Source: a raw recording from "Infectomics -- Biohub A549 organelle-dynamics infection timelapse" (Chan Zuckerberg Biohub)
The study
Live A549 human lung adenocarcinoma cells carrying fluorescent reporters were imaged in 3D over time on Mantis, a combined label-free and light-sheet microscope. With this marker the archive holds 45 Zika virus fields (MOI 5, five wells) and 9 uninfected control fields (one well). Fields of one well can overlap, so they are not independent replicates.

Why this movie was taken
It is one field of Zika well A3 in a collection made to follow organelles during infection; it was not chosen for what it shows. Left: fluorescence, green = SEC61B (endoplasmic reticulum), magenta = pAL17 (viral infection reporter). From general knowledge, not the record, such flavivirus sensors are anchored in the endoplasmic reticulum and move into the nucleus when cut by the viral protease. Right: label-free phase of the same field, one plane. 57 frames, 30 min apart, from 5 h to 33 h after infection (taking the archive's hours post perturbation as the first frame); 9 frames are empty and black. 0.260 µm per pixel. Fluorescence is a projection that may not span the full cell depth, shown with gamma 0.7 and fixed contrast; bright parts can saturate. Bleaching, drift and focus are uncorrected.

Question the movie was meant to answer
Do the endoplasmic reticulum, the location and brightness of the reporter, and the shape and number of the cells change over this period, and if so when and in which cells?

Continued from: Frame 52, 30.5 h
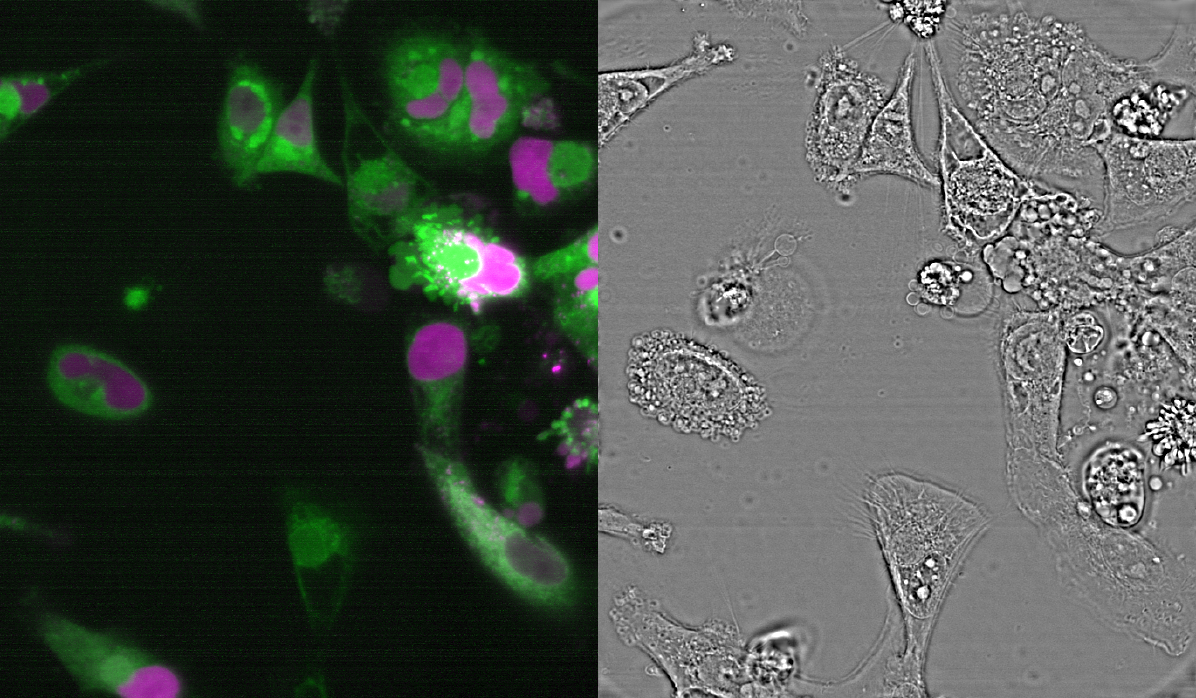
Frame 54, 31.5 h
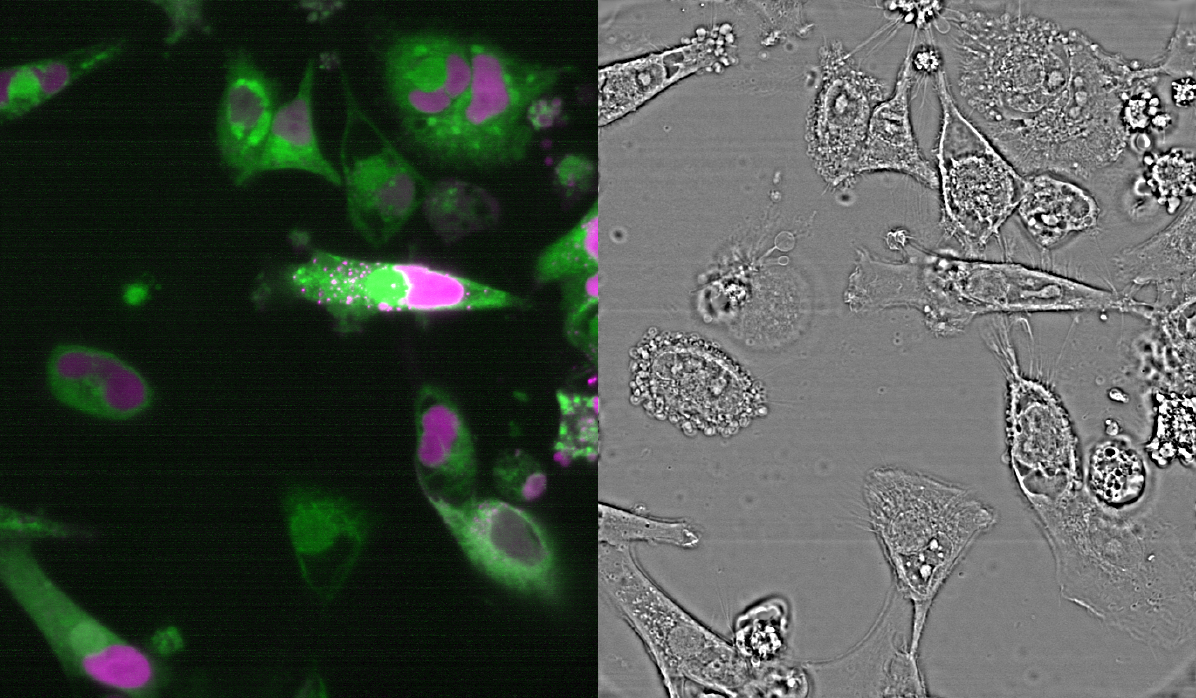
Blebbing proves reversible in the brightest cell. By 31 h the migrant has drawn in most of its SEC61B-filled blebs, and by 31.5 h it is a smooth, tapered cell with a continuous pAL17-filled nucleus beside its ER ball. Cortical contraction during detachment, followed by renewed adhesion, probably explains this. The puncta spread through its trailing cytoplasm, which supports their being its own or engulfed. The dead cell beside the upper group takes another course: its blebbed remains swell into a smooth-edged, vacuolated body with no nuclear pAL17 and little SEC61B, which fits secondary necrosis rather than recovery.

By contrast, the upper-right cell with a notched, pAL17-filled nucleus and ER ball is intact at 31 h but, by 31.5 h, is a blebbed cluster with only a faint SEC61B remnant and a few pAL17 specks. This rapid loss of nuclear reporter fits death with membrane failure. The cell descends from the 18 h division, and nuclear pAL17 in this lineage had roughly tripled since 5 h, from parity with the cytoplasm to more than seven times above it, so the death most likely ends an infection.

Below the migrant, the rounded nucleus becomes lobed again as its cell contracts, leaving retraction fibres and a vacuole-like SEC61B-poor region. Mechanical deformation is likely, without visible return of a compact ER ball.

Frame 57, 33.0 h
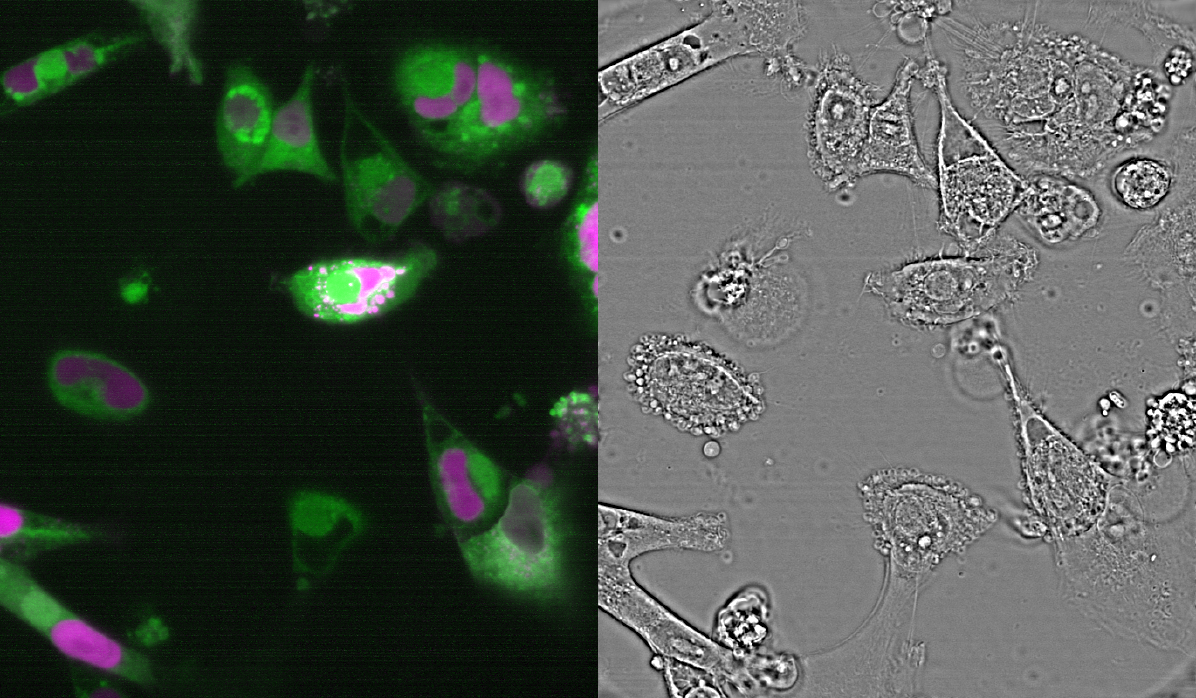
The brightest migrant goes through a second contraction and survives it, but its nucleus does not come out whole. By 32 h it has let go of the substrate, rounded up and thrown out SEC61B-filled blebs. By 33 h it has drawn these in and is a shorter, spreading cell with its ER ball intact. Its pAL17-filled nucleus splits into several lobes from 32.5 h, perhaps squeezed against the ball; early apoptotic fragmentation is also possible.

In the cell below, SEC61B gathers again into an oval mass from 32 h, against a nucleus that bends into a bar. I noted no returning ER ball at 31.5 h, so condensation appears reversible and recurrent. The vacuolated body beside it, probably the corpse of the elongated cell that died at 27 h, loses its SEC61B by 32 h, leaving a fading pAL17 sphere, probably by lysis.

Over the whole movie, the reporter now agrees with the ER changes and late deaths. Nearly every nucleus followed went from no brighter than its cytoplasm to about three to eight times brighter, between about 7 and 26 h, whereas in an uninfected field nuclei stayed dimmer than cytoplasm to 33 h and no compact ER balls persisted. One neighbour here kept a dim nucleus and diffuse SEC61B and is alive at 33 h, its nucleus only slightly indented, as expected of a cell with little or no viral protease. Infection is the likeliest common cause, although only one uninfected well is available.

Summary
A549 cells fold and process proteins in the ER, which Zika uses for its own translation and replication. At 5 h most cells are spread, with SEC61B filling the cytoplasm and pAL17 no brighter in most nuclei than in the cytoplasm, as in uninfected cells. They migrate and keep dividing, with divisions at about 6, 7, 8, 10.5, 11.5-12, 13, 18 and 23.5 h. In four of these, nuclear pAL17 disperses during mitosis and refills at least one daughter nucleus, as expected of a soluble pool. From about 7 h, and in most followed cells by 12 h, pAL17 shifts into the nucleus, as a cut protease sensor should. SEC61B gathers into dense masses beside nuclei from about 9.5-13 h, in many cells by 16.5 h, and many nuclei become notched or lobed. In other Zika-infected cells ER condenses like this between 12 and 24 h, often as a ring beside a bean-shaped nucleus (PMC8699624). Cells die singly at 14.5, probably 16.5 and 19 h, then from 24 h in numbers, with a cluster at 25.5-27 h. By 33 h about a dozen intact cells remain among corpses, while two uninfected fields fill from about half to over four fifths covered. Viral ER remodelling followed by toxicity best explains this sequence.

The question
Yes for this field. The ER changes from diffuse to condensed in most followed cells, and no such masses persist in two uninfected fields. The reporter also changes: of twelve nuclei measured near 24.5-26.5 h, all but one exceeded their cytoplasm, most by three to eight times, against 0.7-0.9 times throughout in an uninfected field. Many nuclei roughly doubled in brightness, although uninfected ones faded, so bleaching is not the cause. The switch is asynchronous: near 7-8 h in the trio's right-hand cell, 10-12 h in many, about 16 h in an upper-group daughter and after 20 h in the strand cell. One cell never switches, keeps diffuse ER and survives. Shape and number change later, with divisions early and deaths mostly after 24 h, though migration prevents an exact count. Limits are hand-followed cells, one uninfected well and no direct stain for virus.

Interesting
1. An ER mass survives mitosis (16.5-19.5 h) and goes mainly to one daughter, which also regains the brighter pAL17 nucleus. The mother's nuclear pAL17 had already more than doubled, so infected ER may be inherited unequally. Confidence is moderate, from one cell. Tracking many divisions, then staining for double-stranded RNA and NS3, would test it.

2. Nuclei become lobed and recover without ER loss, and the one cell that never switches its reporter also lobes without a compact ball (23-24.5 h). Some uninfected nuclei are lobed too. Lobing alone is therefore a poor infection marker, and traction probably contributes alongside ER pressure. I am confident that a ball is not required, less so about the force. Myosin inhibition, or laser-cutting attachments, would separate these causes in infected and control cells.

3. The brightest migrant blebs at 30.5 h and again around 32 h, then recovers both times with its nuclear reporter retained, whereas dying cells lose theirs within about 30 min. Blebbing alone is therefore not death, and may reflect cortical contraction during detachment. The recovery is clear, the cause uncertain. A caspase reporter, membrane-integrity dye and actin marker would distinguish contraction from aborted apoptosis.

